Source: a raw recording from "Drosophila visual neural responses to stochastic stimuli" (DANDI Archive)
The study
The authors image neurons of the motion-detection circuit in the optic lobe of living fruit flies during visual stimulation. They alter ion channel expression in single cell types to ask how the timing of excitatory and inhibitory inputs sets the speed tuning of motion detection.

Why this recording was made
It is one of many, from a female control fly with no manipulation listed (Mi1_GC6f); other flies in the set carry channel manipulations in Mi1. Mi1 neurons are excitatory medulla inputs to T4, the direction-selective cells for light edges. They express GCaMP6f, which brightens as calcium rises. There is one two-photon fluorescence panel (930 nm excitation), in greyscale. The clip runs 0 to 59.69 s in 195 frames, about 0.31 s apart, each averaging 4 raw frames (317-1096 of 10105). Times assume 13 Hz; the series header says 3 Hz, taken to be an error. Averaging hides faster changes. Contrast is fixed, with 1 px smoothing and 2x enlargement. Frames appear already motion-corrected, so black margins or jumps may occur; bleaching is uncorrected. Scale, orientation and the stimulus shown are not recorded. Horizontal stripes or uniform flicker are probably stray stimulus light. The clip was not chosen for its content and may be uneventful.

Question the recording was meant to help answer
How does calcium in Mi1 neurons of control flies vary over time during visual stimulation?

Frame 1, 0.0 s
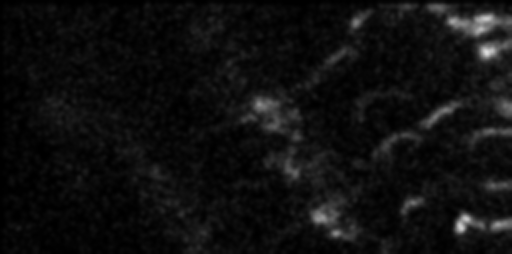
Mi1 neurons carry the ON (brightness-increase) signal through the fly's medulla, roughly one cell per visual column. From other work, light hyperpolarizes the lamina neuron L1, which releases glutamate onto Mi1. Brightening therefore reduces L1's inhibitory output, so Mi1 depolarizes and its calcium rises; both glutamate-gated (GluCl-alpha) and GABA-gated inhibition shape this ON response (PMC6845231). Mi1 is an excitatory input to T4 dendrites in layer M10 (PMC5435463). T4 compares this excitation with input from neighbouring columns, including inhibition, so the time course of Mi1 helps set which motion speeds T4 prefers. This control fly shows how Mi1 calcium behaves with its normal channels.

Here GCaMP6f marks thin, curved neurites that probably link the arbors of individual columns, and a row of patchy swellings across the middle that is probably one terminal or arbor layer, cut where several columns pass through the plane. A fainter, diffuse band beyond it may be another layer or out-of-focus tissue; the layers cannot be named with confidence. Two patches in the row are brighter than the dim one between them, and the brightest processes lie at the far side of the neurites. One frame cannot separate higher calcium from more indicator or better focus, so this is only a baseline, and whether the cells are responding to a stimulus is unknown.

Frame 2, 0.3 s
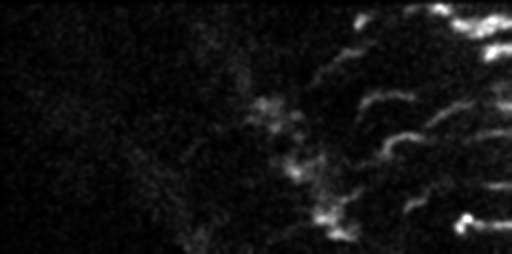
Several Mi1 cells probably take up calcium together, the lowest column most of all. Its arbor brightens by more than a third within 0.3 s with its two patches in place, and a short process joining it becomes visible. The middle swelling rises too, and its brightest part now exceeds that of the upper swelling, which does not brighten. Its earlier dimness was therefore not a fixed difference between columns. The brightest far-side processes also gain signal.

The arch above was faint along most of its course and is now clear along the same course; the arch below is also stronger, while the oblique neurite beside them dims. If these belong to different cells, separate gains and losses of calcium would look like this, and 0.3 s is long enough for GCaMP6f to report them. The brain also shifts slightly sideways between these frames. In other fly preparations muscle contractions push the brain, and in-plane motion correction cannot undo a change in depth, so refocusing may add to these gains.

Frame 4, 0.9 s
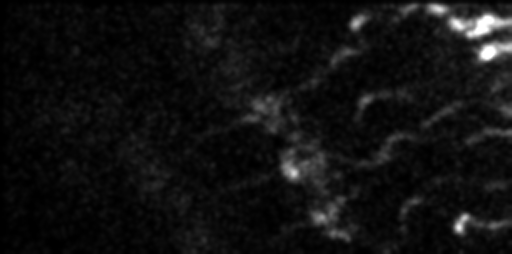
The middle-column Mi1 probably takes up calcium as the lowest column begins to clear it. The middle arbor rises at 0.3 and again at 0.6 s, opening into a ring with one bright edge, and is still strong at 0.9 s. The lowest arbor and lower arch fade over the same time, and the upper arch brightens at 0.6 s before fading. Such piecemeal changes argue against one response shared by all columns, but the brain also shifts slightly from frame to frame, so movement in depth may contribute.

As the middle arbor brightens, more of its cell shows. A thin process now runs from it toward the foot of the lower arch, and the uppermost neurite reaches toward the upper swelling. On the opposite side, faint fibres leave the upper and middle swellings toward the diffuse band. This makes the row more likely an arbor layer that Mi1 axons pass through than a set of endings. From other work, Mi1 is a target of input in M1 and M5 and sends output in M9/10 (PMC6845231), so the row could be M5 and the band the deeper output layer, though this is a guess.

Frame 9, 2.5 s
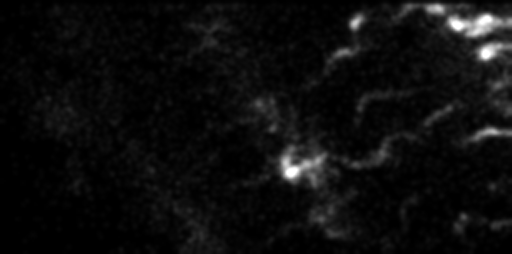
The Mi1 arbor in the middle column probably undergoes a calcium rise of its own, the best candidate so far for a neural response. All three swellings dim until about 1.8 s. The middle one then brightens more than twofold within about 0.3 s and is stronger still at 2.5 s, while its neighbours stay dim. Its bright edge keeps its place, and the arm across the arbor resembles an outline seen more faintly at 1.2 s, as expected if similar branches gained calcium. The thin process leading into it brightens as well, as it should if both are parts of one depolarized cell. If the stimulus brightened over this column alone, weaker L1 inhibition could depolarize this Mi1 and open its calcium channels, but the stimulus is unknown.

Other structures follow different courses. The hooked process near the lowest column has already faded by 1.8 s, and the bright lower far-side process drops sharply at 2.2-2.5 s. The uppermost far-side processes dim and recover with the middle arbor. A change in focus could contribute to these, but little sideways movement accompanies the middle arbor's rise.

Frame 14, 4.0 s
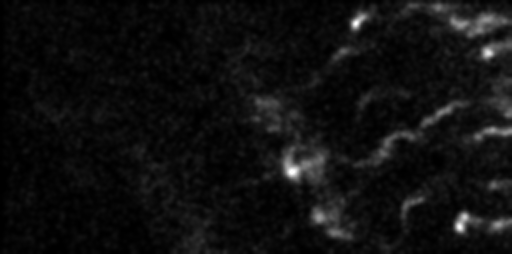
The Mi1 in the middle column is probably clearing its calcium as the lowest column becomes active. The middle arbor stays bright at 2.8 s and fades clearly by 3.1 s, keeping its bright edge and much of its ring. That fits calcium extrusion and buffering, which GCaMP6f can follow within a few hundred milliseconds, and modestly strengthens the response reading. A partial recovery follows at 4.0 s.

The lowest arbor stays faint until 3.7 s, then brightens within about 0.3 s, together with the hooked neurite and a process on the far side. If these belong to one Mi1, depolarization opening calcium channels along the cell could explain their joint rise, though continuity between them is not visible. The oblique neurite also strengthens, while the uppermost far-side processes keep dimming, so the change is not a uniform rise. Differently timed columns would suit a spatially varied stimulus, but a tilt or depth shift could bring the lower structures back into focus.

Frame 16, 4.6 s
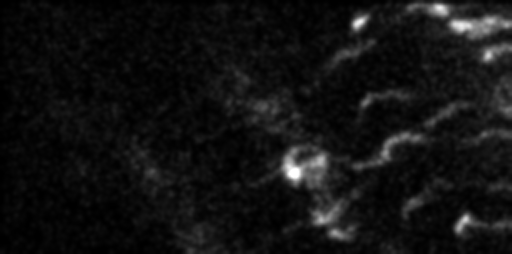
The middle- and lowest-column Mi1 cells probably take up calcium together, about 2 s after the middle column's last rise. Both arbors brighten sharply between 4.0 and 4.3 s. The middle one is still as bright at 4.6 s, with its bright edge and cross-arm in place, as expected if calcium enters the same branches again. The lowest begins to fall, while the upper arbor stays dim, so not every column takes part. Recurring light increments over neighbouring columns could do this, but the stimulus is unknown. Little sideways movement accompanies the joint rise, which favours calcium over refocusing, although movement in depth cannot be excluded.

The thin neurite joins the ring at 4.3 s as the arbor brightens, and a thin fibre leaves the opposite side, supporting an Mi1 axon that passes through the arbor toward a deeper layer. The lowest arbor gains a V-shaped outline by 4.6 s because the process running up from it now shows, probably that column's own axon. The hooked neurite stays bright as the lowest arbor falls, so the two need not belong to one cell.

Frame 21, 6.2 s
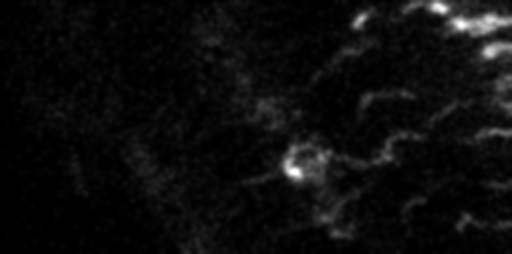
The middle-column Mi1 probably holds its calcium high for about another second, then starts to clear it. Its arbor dips slightly at 4.9 s, is strongest along its bright edge at 5.5 s, and fades by 6.2 s as the cross-arm nearly disappears. A plateau like this would need continued or repeated depolarization to keep calcium channels open, because a single brief entry should decay sooner. The lowest arbor instead declines over most of the interval, so the two columns do not share one time course.

The neurite now runs unbroken into the ring at 5.5-5.8 s, and the thin fibre continues from the opposite side. This strengthens the view that an Mi1 axon passes through this arbor toward a deeper layer.

The stretch next to the ring brightens with the arbor while the lower arch stays weak, so the arch may be another neurite meeting it. The hooked neurite and lower far-side process recover at 5.5 s, when the lowest arbor does not, then fade together by 6.2 s as the uppermost far-side processes strengthen. That pair may belong to a further column; a tilt in focus could also link the opposite changes.

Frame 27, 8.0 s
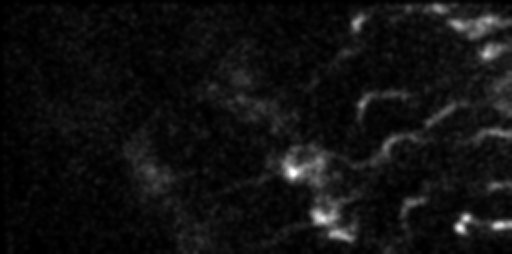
The lowest-column Mi1 probably takes up calcium again, about 4 s after its last rise. Its arbor stays faint through 7.7 s, then brightens more than threefold by 8.0 s, together with the hooked neurite and the lower far-side processes. The same group began rising together at 4.0 s, so these are probably neighbouring cells driven together, or parts of one cell. A recurring stimulus could time this, but so could rhythmic brain movement, because the uppermost far-side processes again fade as the lower ones brighten, as a tilt in focus would produce.

The middle-column Mi1 probably continues clearing calcium until 7.4 s, when its arbor is dimmest, then partly recovers, mostly along its bright edge. A faint fibre also leaves the lowest arbor toward the diffuse band, where one patch is now brighter, consistent with axons continuing to a deeper layer.

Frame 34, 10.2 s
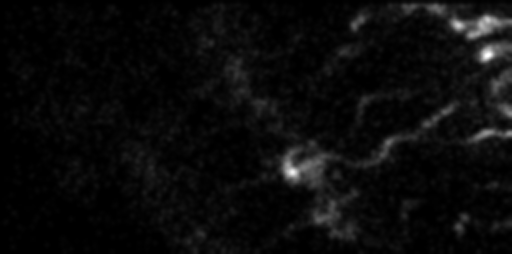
The lowest-column Mi1 probably clears its calcium while the middle column takes it up again. The lowest arbor peaks at 8.9 s, stays bright through 9.2 s, then fades. The middle arbor is weakest at 8.9 s, recovers by 9.5 s and is strongest along its bright edge at 9.8 s, still bright at 10.2 s. A stimulus reaching the columns in turn could do this, although at 4.3 s the two rose together.

The hooked neurite has already faded by 9.2 s, before its neighbouring arbor. Thin neurites can clear calcium faster than arbors because of their high surface-to-volume ratio, but the hooked neurite may simply belong to another cell. By 10.2 s the lower far-side group is nearly gone while upper far-side processes stay moderate, so a returning focus tilt remains possible.

At 9.8-10.2 s the oblique neurite, lower arch and the process entering the middle ring line up as if they were one Mi1 axon. Yet at 8.9 s the arch was bright when that process and the middle arbor were at their dimmest. The arch is therefore probably a separate neurite crossing or running beside the axon.

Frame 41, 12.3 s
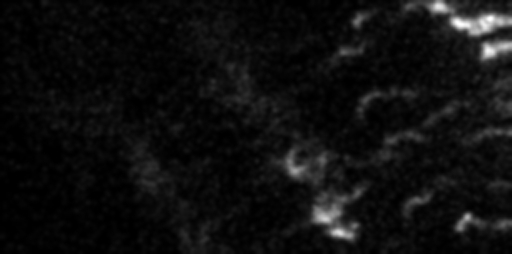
The lowest-column Mi1 probably takes up calcium again, about 4 s after each of its last two rises, if the assumed frame rate is right. Its arbor is faintest at 11.7 s, then brightens at 12.0 s and sharply more by 12.3 s, again with the hooked neurite and the lower far-side process. This regularity suggests one repeating drive, either a cyclic stimulus or rhythmic brain movement.

The middle-column Mi1 probably clears its calcium first: its arbor fades steadily from 10.2 to 11.7 s, along with the axon leading into it. Both arbors are then dim together, so they do not simply alternate.

The upper far-side processes strengthen near 11 s and have only partly faded when the lower ones rise, so the focus tilt I invoked earlier explains this cycle less well. Movement may still contribute, because the brain shifts sideways more than usual between 12.0 and 12.3 s, just as the lowest arbor jumps and the middle one returns as an open ring without its cross-arm.

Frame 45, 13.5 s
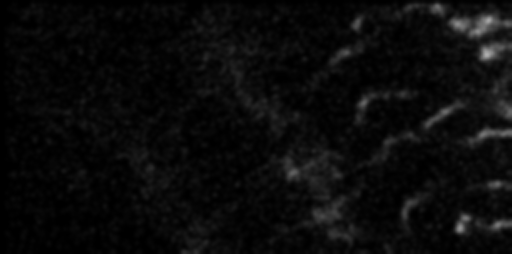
The Mi1 cells in the lowest and middle columns probably both clear calcium over this interval. The lowest arbor is still bright at 12.6 s and drops by over a third at 12.9 s, while the middle one fades more gradually through 13.5 s. The upper far-side processes and the diffuse band also dim. A shared fall would follow if light decreased over several columns, because stronger L1 inhibition would close Mi1 calcium channels, but the stimulus is unknown.

Not everything falls. The hooked neurite and lower far-side process stay bright through 13.2 s after the lowest arbor has dropped, which makes it more likely that they belong to another cell than to that arbor's Mi1. The oblique neurite and one horizontal far-side process are also clearer than at 12.3 s. Separate calcium in these cells could explain this, as could neurites coming into focus as the arbors leave it.

The lowest arbor's latest rise ends sooner than the one before, and the middle arbor does not take over. This weakens my idea of a stimulus reaching the columns in turn on a fixed cycle.

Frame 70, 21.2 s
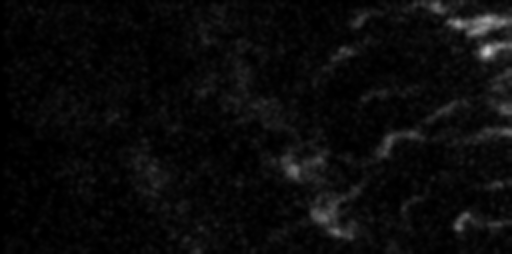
Mi1 cells across several columns probably undergo a shared calcium rise, spread over about 3 s. After a brief rebound of the lowest arbor at 14.2-14.5 s, most processes are dim by 15.4 s. The lowest arbor brightens first, from 16.0 s, and peaks at 18.2 s. The hooked neurite and lower far-side process peak at 17.8 s, the middle arbor rises by 18.2 s, and by 18.8 s the uppermost neurite and uppermost far-side processes have joined. One compact far-side swelling roughly doubles while staying round and in place, as expected from calcium entry. A light increment reaching many columns could relieve L1 inhibition, but these staggered starts fit one shared trigger less well, and the stimulus is unknown.

The arbors have faded by 20.0-20.3 s, while the far-side processes stay bright until then and dim by 21.2 s. The lowest arbor returns briefly at 20.6 s, so its column is probably driven again. The upper arch appears only at 19.7-20.0 s, as the arbors fade; it may be another cell's neurite, or a depth shift may have sharpened it.

The upper far-side processes and lower arbors are bright together at 18.8 s, so the focus tilt I proposed earlier cannot explain every cycle. A fibre again leaves the lowest arbor toward the diffuse band, supporting an axon continuing to a deeper layer.

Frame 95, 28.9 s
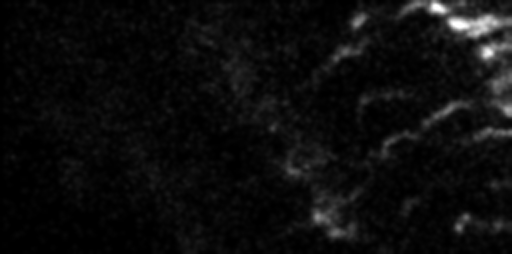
Mi1 cells in several columns probably lose calcium together and then regain it in stages. The arbors, axons and far-side processes dim until about 24.6 s, and the deeper band fades after a brief gain at 22.5-22.8 s. The upper arbor does the opposite, becoming visible at 24.3-24.6 s when the middle one is dimmest. The compact far-side swelling dims with its neighbours and recovers first, by 25.8 s.

The middle arbor keeps its bright edge at 26.5 s as the lowest nearly vanishes. Both then brighten at 27.1-27.4 s, the lowest about fourfold, with the hooked neurite and lower far-side process. They weaken by 28.3 s, while the uppermost far-side processes strengthen from 27.7 s, joined by the upper neurites. The lowest arbor recovers by 28.9 s as the middle one falls, so the columns separate again. Renewed light increments could relieve L1 inhibition and reopen Mi1 calcium channels, though depth movement may contribute. The recovery rules out bleaching as the main cause of the earlier dimming.

The lowest arbor is faint at 24.3 s, when my proposed four-second rhythm predicted another rise, so a fixed cycle now looks unlikely.

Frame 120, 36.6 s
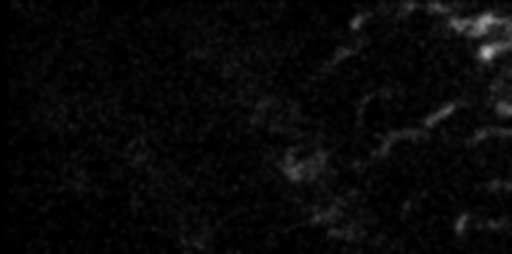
The middle-column Mi1 probably undergoes two more clear calcium rises, at 29.5-29.8 and 35.4 s. At 28.9 s its arbor is a faint ring. By 29.5 s the ring is more than twice as bright with nearly the same outline, as expected if calcium enters the branches already in view, and by 30.2 s the axon runs unbroken into it. The arbor fades by 30.8 s, doubles within a single frame at 35.4 s along its bright edge, and is dim again by 36.3 s. Calcium is therefore probably cleared within about a second each time.

The lowest arbor follows its own course: it brightens at 33.2 s, when the middle one changes little, and is weakening during the rise at 35.4 s. The columns again differ, as repeated local light increments could make them. The axon next to the middle arbor strengthens with both peaks, as expected for one cell, and almost no sideways movement accompanies the second, although depth movement cannot be excluded.

The uppermost far-side processes and compact swelling dip at 30.2 s, peak at 30.8 s, and stay dimmer after 33.5 s. Lower calcium or depth drift could explain this; the second arbor peak argues against bleaching alone.

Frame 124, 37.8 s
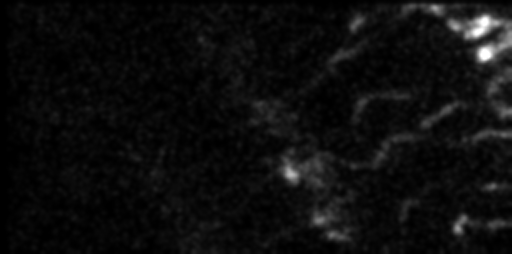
Mi1 cells in several columns probably take up calcium together, in a broad rise like the one at 18.8 s. The middle and lowest arbors are faint at 36.9 s and begin to recover together at 37.2 s. The uppermost far-side processes follow at 37.5 s, and by 37.8 s the middle arbor has brightened sharply and the lowest more modestly. The compact far-side swelling gains strongly while staying round and in place, which favours calcium entry. A light increment across several columns could depolarize these cells together, but the stimulus is unknown.

The axon's link to the middle arbor brightens with it, as expected for one cell, while the oblique segment hardly changes, so it probably belongs to another. The upper arch, almost absent at 37.5 s, appears along its length at 37.8 s. Calcium in that neurite could rise with the rest, but the brain also makes one of its larger sideways shifts between these frames, so movement in depth may contribute to all these gains.

The far-side recovery shows that bleaching was not the main cause of the earlier dimming there.

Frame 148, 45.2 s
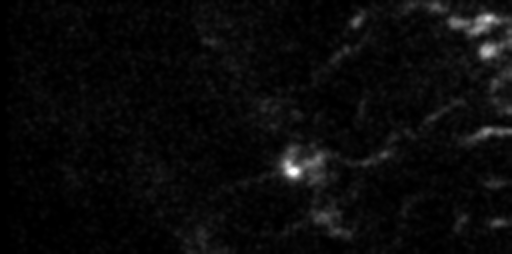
The middle-column Mi1 probably takes up calcium in three separate bursts. Its arbor weakens by 40.3 s, peaks at 41.8 s, falls by 43.1 s, doubles within a single frame at 43.4 s and falls again, then brightens at 45.2 s along the same edge and cross-arm. Repeated entry of this kind would suit recurring light increments over the column, but the stimulus is unknown. The lowest arbor instead stays bright through 39.1 s and declines by 43.7 s, so the shared rise has given way to separate time courses. The uppermost far-side processes peak at 41.8 and 44.0 s and fade as the last burst begins, so they overlap the middle arbor only at times.

At 42.8 s the lower arch and a horizontal far-side process brighten while the middle arbor is falling, then dim. These are probably neurites of other cells that take up calcium on their own, though a process moving through focus could look the same. The oblique segment gains only a little.

A fibre leaving the middle arbor now reaches well toward the diffuse band, further supporting an Mi1 axon continuing to a deeper layer.

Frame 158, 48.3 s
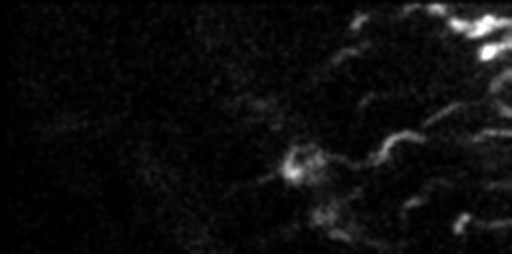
The middle-column Mi1 undergoes the clearest calcium rise so far, probably along the whole cell. Its arbor brightens about threefold to a peak at 45.8 s. The adjoining axon, the fibre beyond it and a patch in the diffuse band brighten with it, then fall to about half or less within about a second. Neighbouring arbors change little and the brain hardly moves sideways, so calcium entry explains this much better than refocusing. The fibre points toward the band and is seen only in pieces, but the matched timing makes the patch probably this Mi1's deeper terminal, where a calcium rise would drive transmitter release. Partial rises of the arbor follow at 47.4 and 48.0 s.

The uppermost far-side processes and compact swelling stay moderate through 47.7 s, then brighten strongly by 48.3 s while keeping their outlines. This favours fast calcium entry in other cells, perhaps after a light increment.

The upper bend and the hooked neurite emerge from 47.1-47.4 s. The bend doubles by 48.3 s, while the middle arbor and the axon next to it gain nothing, so it is probably another cell's neurite beside that axon. Movement through focus could still add to its gain.

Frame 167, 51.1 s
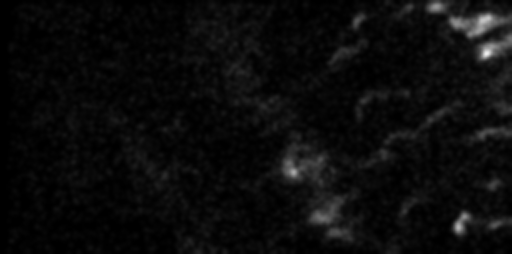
The upper far-side Mi1 processes probably receive repeated calcium entry before clearing it. They and the compact swelling are very bright at 48.6 s, dip at 48.9 s, brighten again at 49.5 s, and only then decline to about half by 51.1 s, with nearly unchanged outlines. The second peak means the slow overall fall is not simply GCaMP6f decay after one entry; further weak input probably prolongs it.

The middle arbor falls to a minimum at 49.5 s and partly recovers by 50.8 s, while the lowest one peaks at 48.9 and 50.2 s, so the columns again differ. The deeper diffuse band brightens briefly at 50.5 s, when the middle arbor is weak. Part of this gain lies away from the patch that rose with the middle arbor at 45.8 s, so terminals of other columns probably contribute, and it does not contradict the earlier match.

The upper arch strengthens modestly at 50.5 s, perhaps from its own calcium or a small depth change. The oblique segment lies close to the tip of the lower arch at 49.8 s and again at 51.1 s, but nearness in one plane does not show that they are joined.

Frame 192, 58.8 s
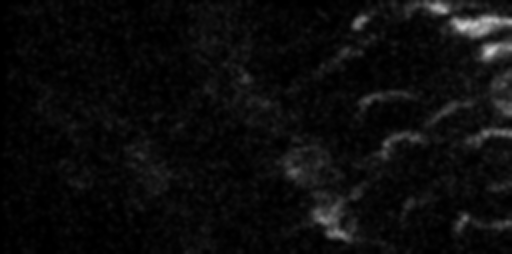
Mi1 cells in the columns again take up calcium at partly different times. The middle and lowest arbors are dim at 52.3 s. The upper arbor then appears at 52.6 s, its clearest showing in many seconds. The middle one rises at 52.9-53.2 s and again from 54.2 to 55.4 s, along its usual bright edge, while the lowest peaks at 53.8 and 55.7 s, when the middle is lower. At 57.8 s the middle arbor doubles within 0.3 s as the lowest also gains. By 58.8 s it is only a dim ring, while the lowest stays bright with the uppermost far-side processes and faint patches in the deeper band. Different local light histories could explain this, but the stimulus is unknown.

Both arches are clear late on, the upper from 57.8 s and the lower by 58.8 s, and the brain shifts sideways more than usual at 58.2-58.5 s, so depth movement may contribute there. A rounded far-side profile with a dim centre appears at 53.5 s and returns by 58.8 s; it may be another column's outer arbor, or a cell body whose nucleus excludes GCaMP6f.

The compact swelling brightens at 51.7 and 56.6 s, then elongates into its process by 58.8 s, so my earlier use of its steady shape as evidence for calcium does not hold here.

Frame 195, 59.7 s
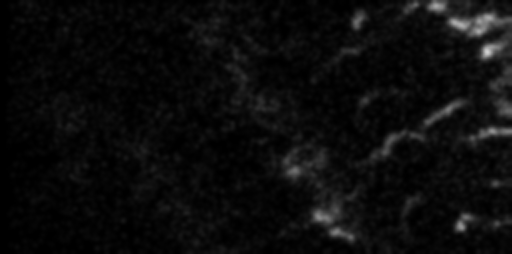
Mi1 cells show no broad shared calcium response in this last second; separate neurites change on their own. The upper arch nearly vanishes within about 0.3 s while the lower arch stays bright and the oblique segment strengthens steadily. Calcium clearing from one thin neurite could do this, as could that neurite leaving focus. Sideways movement is small here, which gives refocusing no particular support.

The lower far-side process more than doubles at 59.1 s, as the lowest arbor dips, then stays fairly bright while that arbor recovers its two patches by 59.7 s. The middle arbor gains only slightly along its usual edge by 59.7 s, and its axon does not brighten with it, so a response there is doubtful.

The rounded far-side profile breaks into patches by 59.4 s, which favours an arbor over the cell body I suggested. The lower arch's tip now turns away from the oblique segment, leaving a small gap, so they are probably two neurites passing at different depths.

Overall, this control fly shows probable Mi1 calcium rises that often differ between columns, the clearest being the middle column's at 45.8 s. Without the stimulus or a calcium-independent marker, their cause and exact size cannot be separated cleanly from motion.

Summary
Mi1 neurons carry brightness-increase signals through the medulla to T4. From other work, light reduces L1's inhibitory output, so Mi1 depolarizes and its calcium rises, with both glutamate- and GABA-gated inhibition shaping the response (PMC6845231). GCaMP6f here shows arbors of about three columns, probably in layer M5, with thin axons reaching them and a faint band beyond that is probably the deeper M9/10 layer. A second recording from this fly shows the same order of layers.

The middle arbor brightens near 0.6, 2.5, 4.3-5.5, 9.8, 29.5, 35.4, 41.8, 43.4, 45.8 and 57.8 s, fading between. The lowest arbor rises near 0.3, 4.3, 8.0-8.9, 12.3, 16.9-18.2, 20.6, 27.4 and 48.9 s, sometimes with the middle one (4.3, 27.4 s) but mostly not, and no fixed cycle holds. The upper arbor is bright until about 1.2 s and later shows mainly brief, weaker rises. Broader rises at 18.8 and 37.8 s include far-side processes, which brighten again at 48.3-48.6 s. Thin neurites also come and go on separate time courses. The brain shifts slightly in plane throughout, so movement in depth may add to some changes.

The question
The movie answers this partly. Mi1 GCaMP6f signal varies over fractions of a second to several seconds, and columns differ: over the whole clip the middle and lowest arbors hardly share a time course (correlation about 0.15 after removing slow trends and local glow). Each arbor instead varies with its own processes. The middle arbor's axon (0.90), the fibre leaving it (0.72) and a patch in the deep band (0.55) follow it, while the lowest arbor's processes follow that arbor (0.7-0.8). The best event is at 45.8 s, when the middle column's axon, arbor and deep patch brighten together, the arbor about threefold, and then fall to about half or less within about a second, with little change in neighbouring arbors and hardly any sideways movement. This is hard to explain by refocusing. In-plane position explains little of the brightness of the main structures measured (at most about 14%). Signal is lower after the first 12 s, but later recoveries argue against bleaching as the main cause. No response can be tied to light because the stimulus is unknown, and depth motion cannot be subtracted. Response kinetics therefore cannot be measured, and one control recording cannot show an effect of channel manipulation.

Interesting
1. The middle arbor is repeatedly brightest at the same edge (4.6, 37.8 and 59.7 s). This could be a site of strong calcium entry, or simply a thicker branch holding more indicator. I am confident it recurs but not why. Co-expressing a calcium-independent red marker and taking the ratio would separate these.

2. A patch in the deep band rises with the middle arbor, most clearly at 45.8 s, so the signal probably spreads along one Mi1 to its output layer. My confidence is moderate, because the fibre between them is seen only in pieces. The lower arch and oblique neurite, which look joined to this axon in some frames, do not share its time course and probably belong to other cells. Labelling single Mi1 cells and imaging their layers in fast volumes during local flashes would test both points.

3. The upper arbor is among the brightest at 0.0 s, roughly halves by 1.8 s, partly recovers near 6.5 s and is weak for most of the rest, though it reappears briefly at 29.5 and 52.6 s. It could have adapted, been inhibited, or moved partly out of focus. The movie cannot choose between these. Repeated local light steps during volume imaging would show whether the dimming follows stimulus history or depth.

